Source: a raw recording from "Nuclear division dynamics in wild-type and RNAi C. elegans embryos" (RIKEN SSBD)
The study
A collection of 3D time-lapse recordings of early C. elegans embryos, either wild type or with one gene silenced by RNAi, made to measure nuclear division dynamics.

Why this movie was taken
It is one of the wild-type (N2) recordings, with no gene silenced; the collection also holds RNAi embryos. Nobody chose it for what it shows, so it may be uneventful. Imaging is label-free DIC: there is no fluorescent marker, and contrast comes from differences in optical path, giving a shaded-relief look. The six panels (three across, two down) are six focal planes of the same embryo, 3.5 µm apart, in reading order, so a nucleus can pass from one panel to the next. They are single planes, not a projection, and material between planes may be missed. Scale 0.158 µm per pixel. There are 180 frames, 40 s apart, from 0 to 119.3 min. Time zero is the start of recording; time since fertilisation is not recorded. Anterior is not marked. Each frame was shrunk and divided by its median brightness, so overall brightness changes between frames are not meaningful. Seven frames are missing from this copy and are black; these are gaps, not events.

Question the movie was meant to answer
When and where do nuclei divide in an untreated early embryo, and how do their number, position and appearance change over time?

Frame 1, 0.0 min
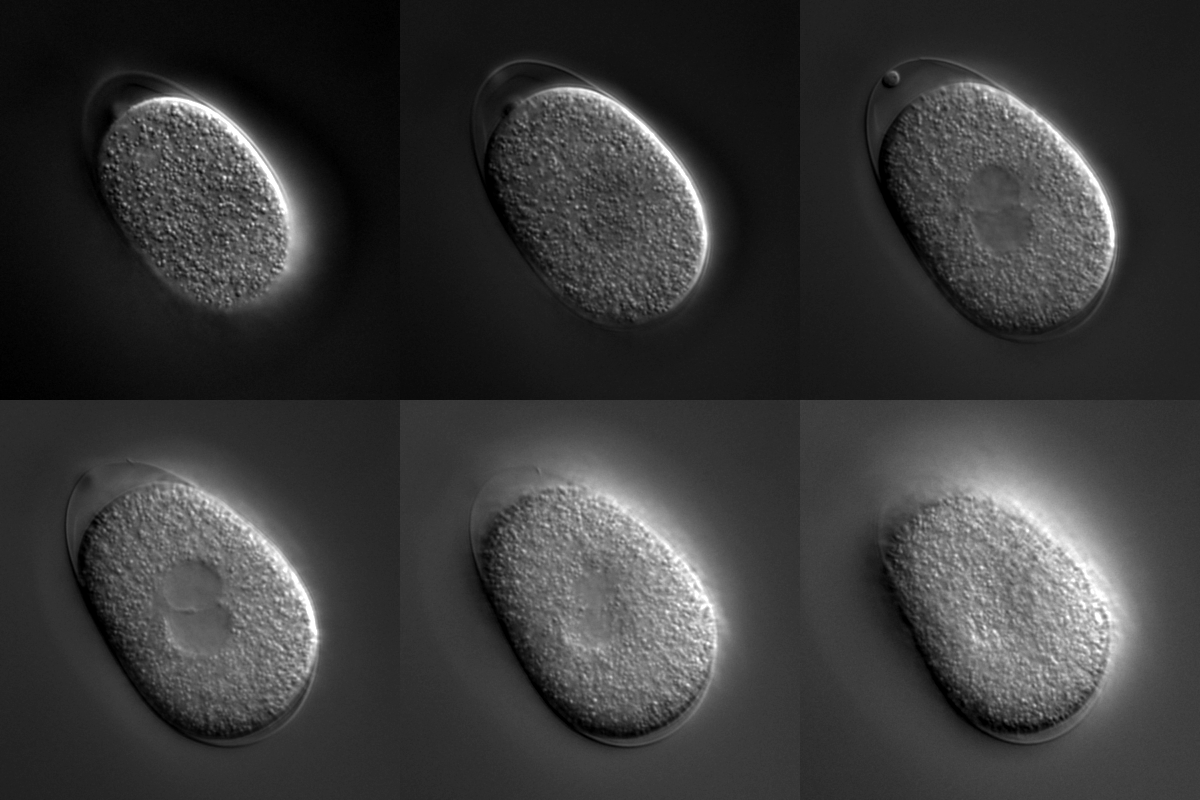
This is a one-cell *C. elegans* embryo, P0, in its eggshell. Its cytoplasm is packed with yolk and lipid granules, and nuclei appear in DIC as smooth areas because they exclude those granules. In work on this species, the sperm brings the centrosomes and sets the posterior end. PAR proteins then polarise the cortex, and dynein and microtubules bring the two pronuclei together, centre them and rotate them so that the spindle forms along the long axis. Unequal cortical pulling then makes the first division asymmetric, giving a larger AB and a smaller P1, which keep different cell-cycle times. The recording tests when and where each of these nuclear divisions happens without any gene silenced.

The zygote has finished pronuclear migration but has not entered mitosis. Two smooth pronuclei press together at mid-cell in the middle planes, with the boundary between them still distinct, so both envelopes are probably largely intact. They are stacked roughly along the long axis, and since centrosomes usually sit at the edges of the junction, rotation is probably incomplete; the centrosomes themselves are not resolved. A small round body in the gap under the shell is probably a polar body, suggesting that this end is anterior.

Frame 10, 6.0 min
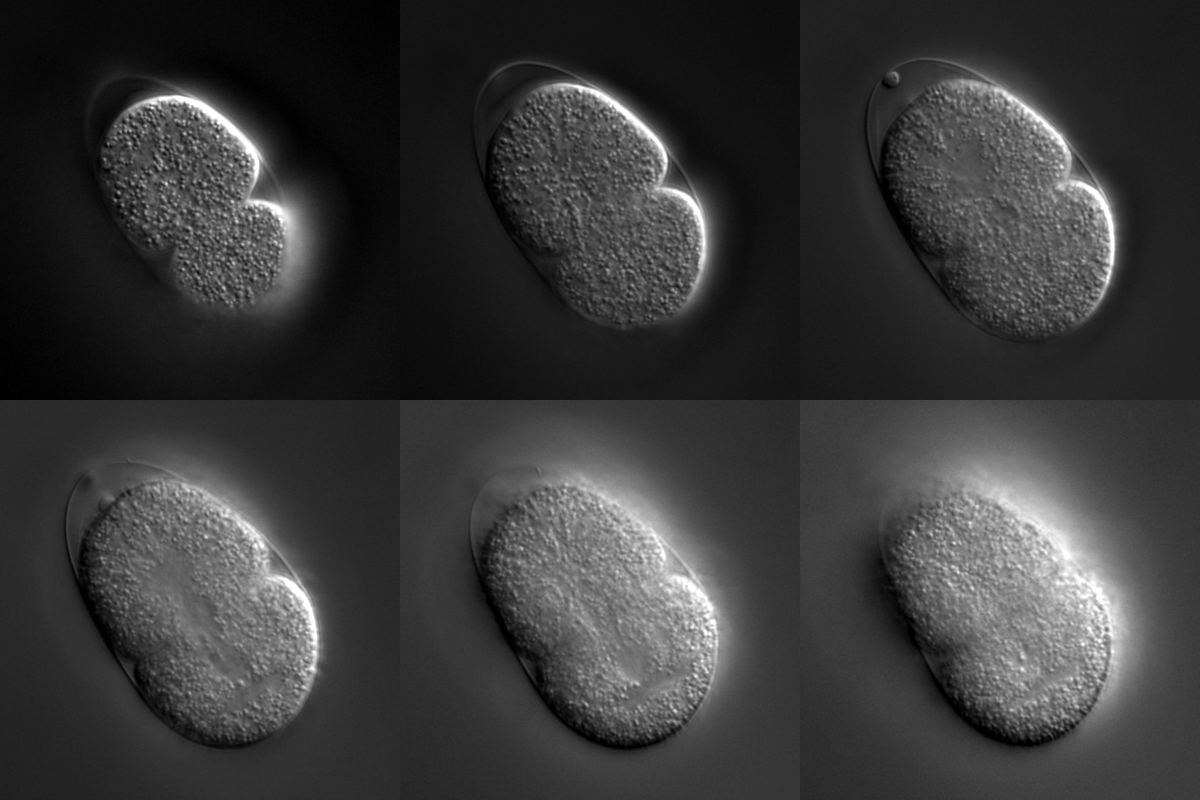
P0 has gone through mitosis and is now in cytokinesis. By 1.3 min the smooth pronuclear area has shrunk, and the short line left at the junction has tilted toward the long axis, so rotation was probably still continuing. By 2.0 to 2.7 min the round outlines are gone. The envelopes have therefore probably broken down, letting cytoplasm mix in as the spindle assembles. Chromosomes are not resolved, so anaphase onset cannot be timed here.

By 4.7 min a furrow indents both sides, and it deepens by 6.0 min, more on one flank, but does not yet separate the cells. Spindle signals probably activate RhoA there, driving an actomyosin ring. Granule-poor zones now lie along the long axis, so the spindle aligned with it. The anterior zone is broad, with radiating streaks, while the posterior one, in a deeper plane, is flattened crosswise, as wild-type posterior asters become under stronger cortical pulling. The larger future cell lies on the polar-body side, supporting that end as anterior and making it the future AB.

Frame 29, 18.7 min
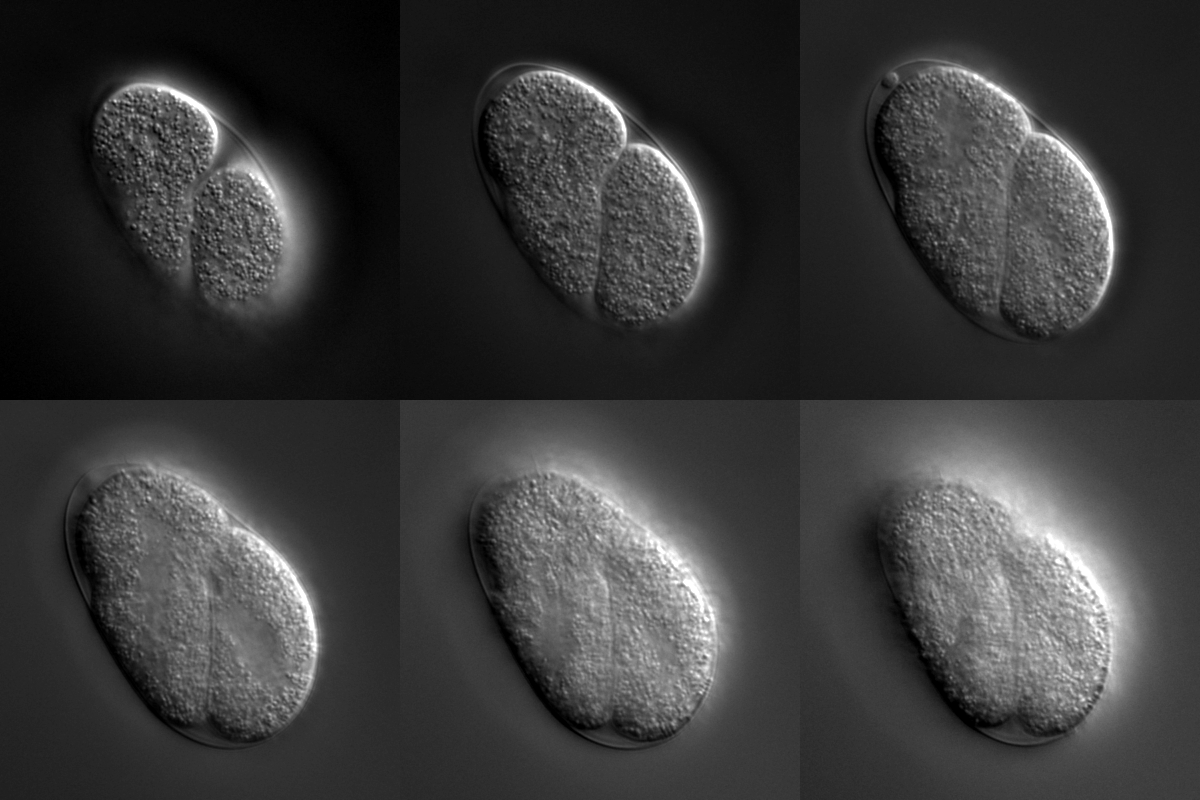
P0's two daughters have passed through interphase, and AB is now dividing ahead of P1. A complete boundary separates larger AB from P1 in the shallow planes by 8.0 min. Small smooth nuclei then re-form and swell until 14.7 min, as rebuilt envelopes import protein and take up membrane. P1's nucleus starts near the posterior cortex and moves toward the cell centre, probably carried by its centrosomes, which in wild type turn onto the long axis.

Between 14.7 and 18.7 min AB loses its round nucleus and gains a long granule-poor zone running from an anterior, shallow region to a posterior, deeper one, probably an anaphase spindle. AB has stretched, and its boundary with P1 has swung from crosswise to steeply oblique. A spindle lengthening in a confining shell would skew AB and displace P1 this way. P1's nucleus, still sharply round at 15.3 min, is now one diffuse central zone with no round outline, so P1 is probably already in mitosis, a little behind AB. That fits its slower cycle, known to involve PAR-dependent differences in mitotic regulators and checkpoint activity.

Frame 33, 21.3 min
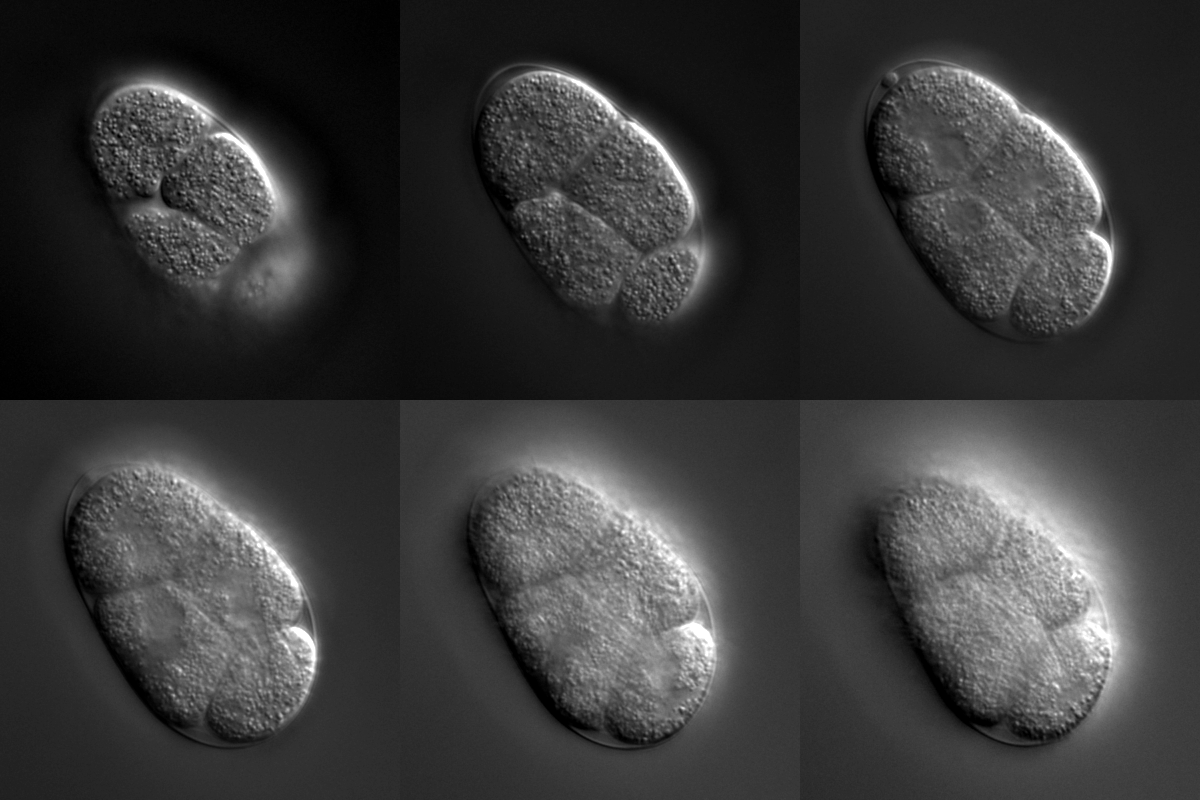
AB completes its division and P1 follows within about 1.5 min, giving four cells. AB's furrow already spans the shallowest plane at 19.3 min, and a boundary crosses AB in all the shallow planes by 20.7 min, while P1 keeps a granule-poor zone along its length, probably its spindle. P1 then bends around the posterior AB daughter and furrows by 20.7 min. By 21.3 min it is split in a shallow plane, though closure is unclear deeper.

P1's cleavage is unequal: small P2 lies at the posterior pole and larger EMS along one flank, with ABp opposite and ABa anterior. The skewed spindles and tight shell probably drive this diamond packing, marking ABp's side as dorsal. ABp also touches P2, the contact known to carry Notch signalling. Small smooth nuclei are re-forming in the AB daughters, clearest in ABp.

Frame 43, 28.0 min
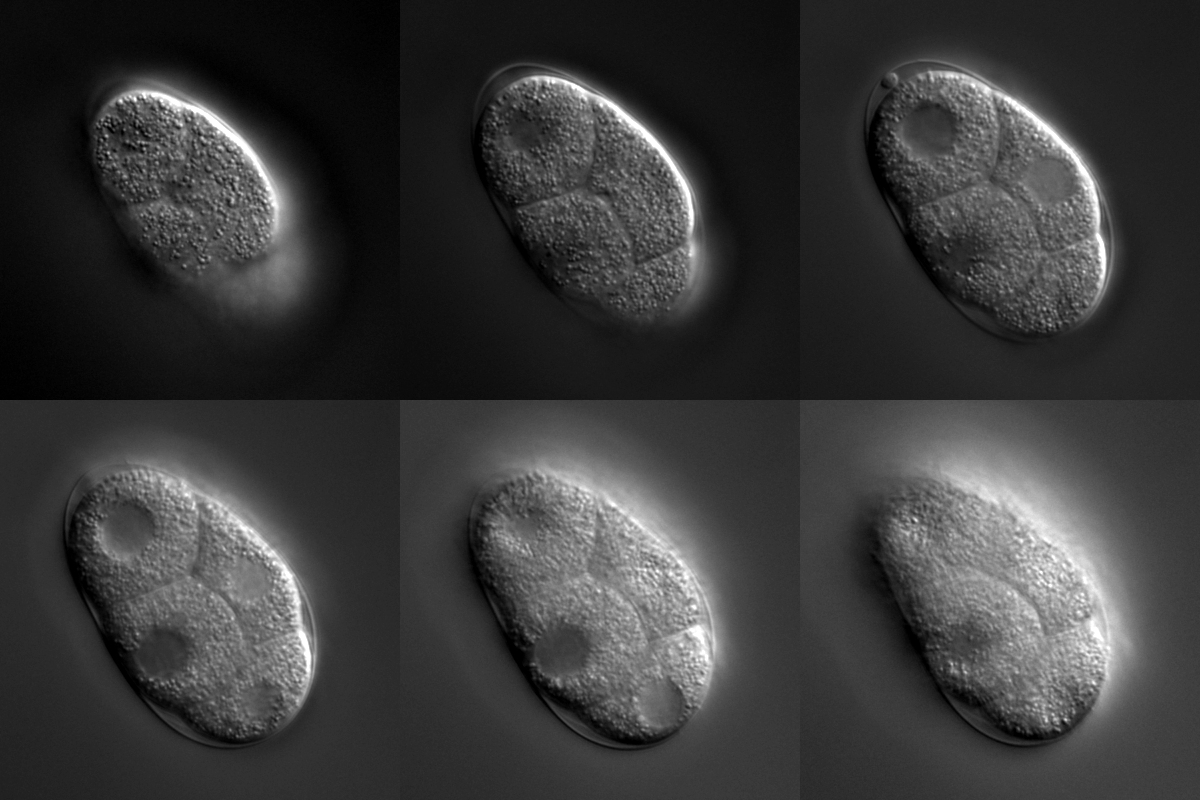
All four cells are now in interphase, rebuilding their nuclei and settling against one another, and none shows a spindle or furrow. ABa and ABp lead: their nuclei are distinct by 24.7 min and then swell into the large, round, granule-free areas seen at 28.0 min, probably by importing protein and adding envelope membrane. EMS and P2 also have clear nuclei, but smaller ones. The later division of P1 and the smaller size of its daughters could both contribute. P2's nucleus lies in a deeper plane, close to the posterior cortex.

The cells also pack more tightly. The gap among ABa, ABp and EMS closes by about 23 min, while P2 still stands out as a rounded lobe at 24.7 min and flattens against its neighbours by 26 to 28 min. Cortical tension probably falls as the cells leave cytokinesis, letting E-cadherin-based adhesion broaden contacts inside the shell. ABp now bulges against ABa and EMS, and keeps its contact with P2.

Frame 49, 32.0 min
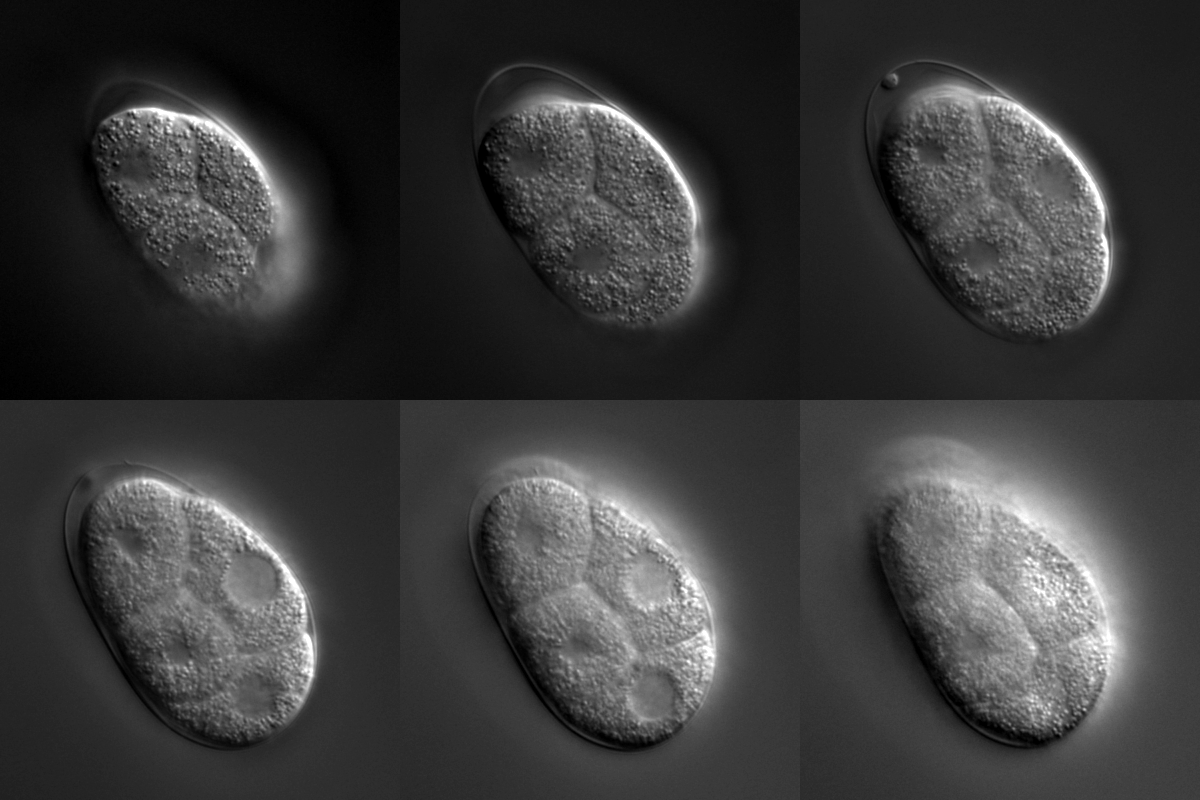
ABa and ABp enter mitosis together while EMS and P2 remain in interphase, so the AB lineage again divides first. Their large nuclei fade from about 29.3 min and lose their round outlines by 31.3 min, probably as the envelopes break down. By 32.0 min each cell has granule-poor zones near the same place in both shallow and deep planes, with radiating streaks in ABa. These probably belong to a spindle running mainly through the depth of the embryo, the future left-right axis. Such a spindle would place the furrow nearly parallel to the focal planes, so early cleavage could be missed here.

Between 30.7 and 32.0 min ABa draws back from the anterior shell, and the boundaries between ABa, ABp and EMS sharpen in the shallowest plane. Mitotic cortical tension and lengthening along depth could both cause this. EMS and P2 keep round nuclei; the EMS nucleus is now clearest about one plane deeper, while P2's sits slightly farther from the posterior cortex.

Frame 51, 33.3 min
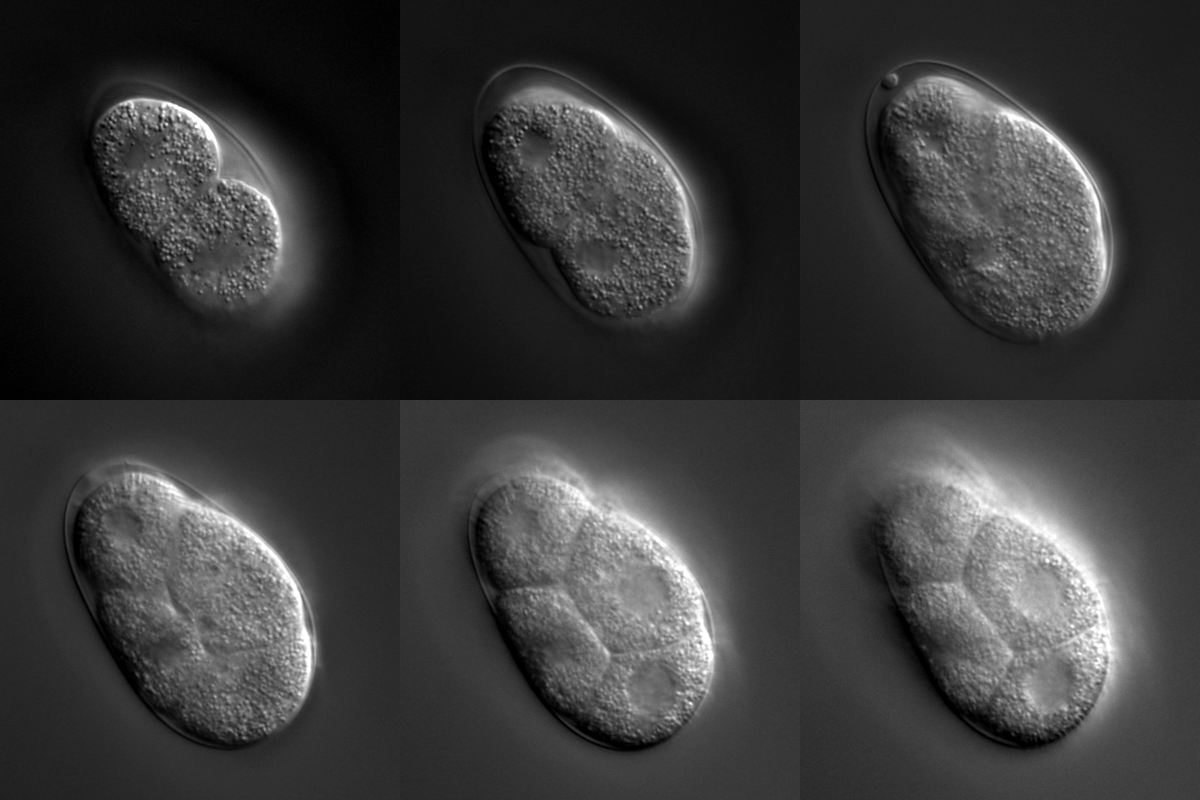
ABa and ABp divide together through the embryo's depth, producing two layers of AB daughters, so the embryo is probably passing from four cells to six. At 32.7 min the internal boundaries vanish from the shallow planes. By 33.3 min two rounded lobes separated by a cleft fill those planes, while two further AB-derived cells lie deeper along the dorsal flank. Each has a granule-poor zone, most likely around a spindle pole. The furrows lie nearly parallel to the focal planes, so their closure is not resolved.

EMS and P2 stay in interphase, but their nuclei move about one plane deeper, and the shallow AB cells now cover them. The polar body stays put, so the cells probably turned inside the shell as the AB spindles lengthened and tilted. The deep ABa-ABp boundary meets the flank farther anterior than the shallow cleft. In wild type, actomyosin-driven chiral skewing moves the left daughters anteriorly, so the deep side is probably left.

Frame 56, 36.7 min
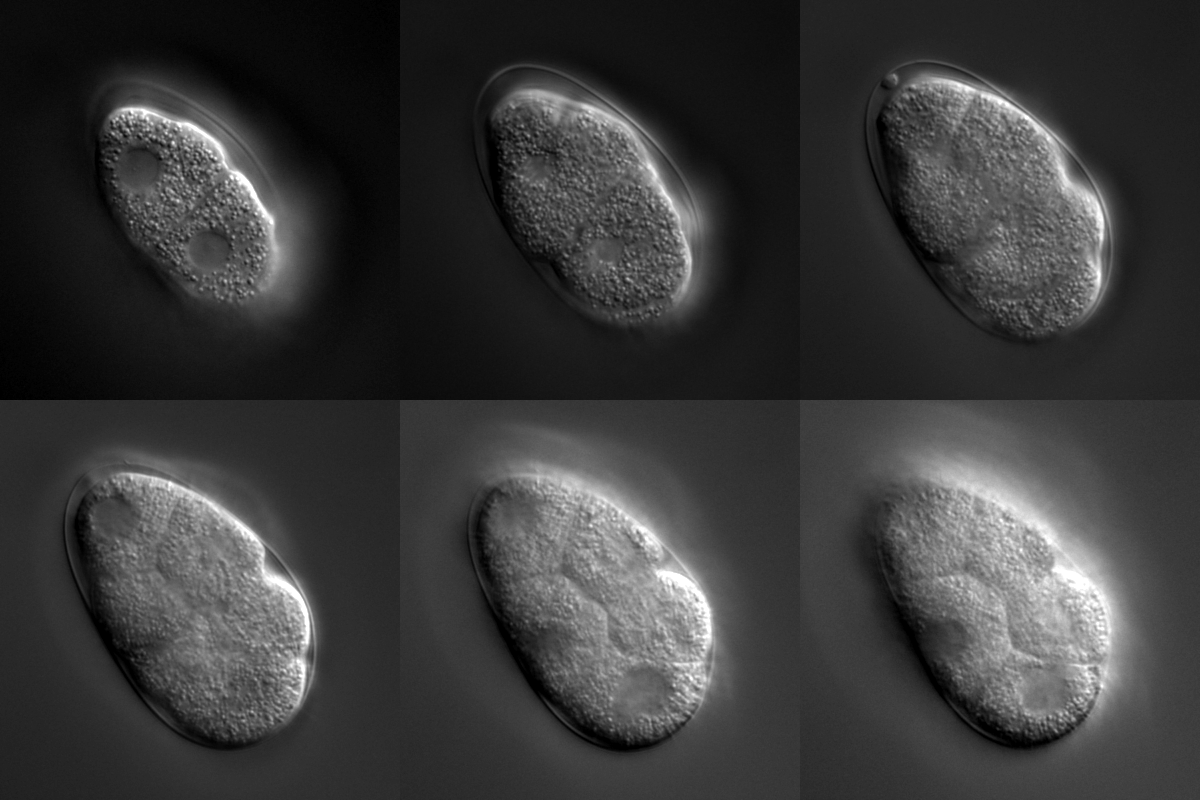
EMS now divides while the AB daughters return to interphase and P2 waits. In the deeper planes the EMS nucleus loses its round outline between 34.0 and 35.3 min, so its envelope has probably broken down. EMS then stretches along the anterior-posterior axis and fills the ventral notch beside the anterior AB daughters by 36.0 min, probably as its anaphase spindle lengthens. A furrow cuts deeply into its ventral flank by 36.7 min, separating an anterior lobe, the future MS, from a posterior one against P2, the future E. Closure is not yet visible. In wild type, Wnt and Src signals from P2 orient this spindle and make the touching daughter endodermal; the axis here fits that.

The shallow AB daughters have re-formed distinct round nuclei with a boundary between them, and smooth nuclear areas also appear in the deep pair, supporting completed division and a six-cell stage. P2 keeps its round nucleus, consistent with the slower germline cycle.

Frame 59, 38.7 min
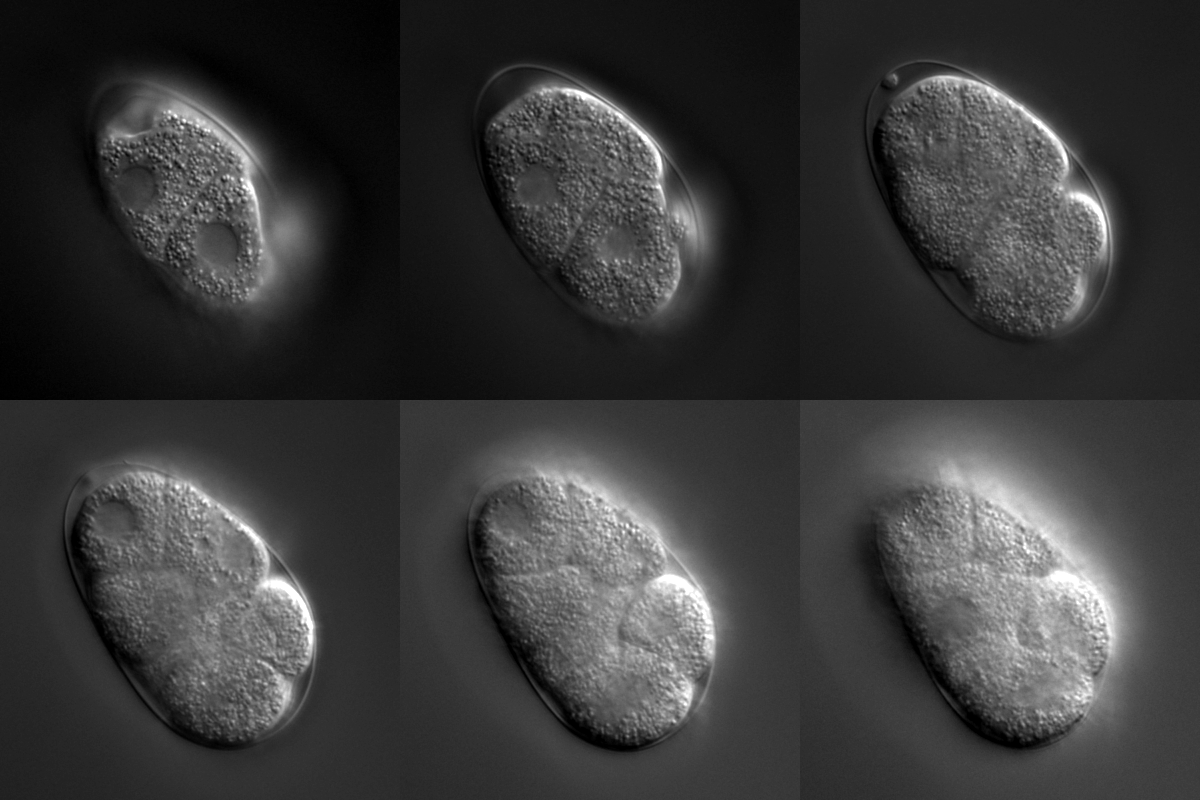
EMS appears to finish its division, putting the embryo at about seven cells, while P2 starts to follow. The ventral furrow closes down around a rounded posterior E, whose outline looks continuous in the deeper planes by 38.7 min. MS lies anterior to it beside the deep anterior AB cell (probably ABal). MS shows a small smooth patch by 37.3 min that widens by 38.7 min, probably its nucleus re-forming; E's is less distinct. The presumed ABpl changes shape as EMS divides: its wavy anterior border straightens and its cytoplasm fills the space between MS and E in mid-depth. It may be yielding passively as the daughters separate and round up.

P2's nucleus, sharply round at 36.7 min, becomes a diffuse granule-poor zone by 38.7 min. P2 is therefore probably in prophase or at envelope breakdown, though movement in depth could add to the fading. The shallow AB nuclei remain round, with the posterior one enlarging, so these cells are still in interphase. Their shared boundary sharpens, and the anterior cell withdraws from the shell in the shallowest plane.

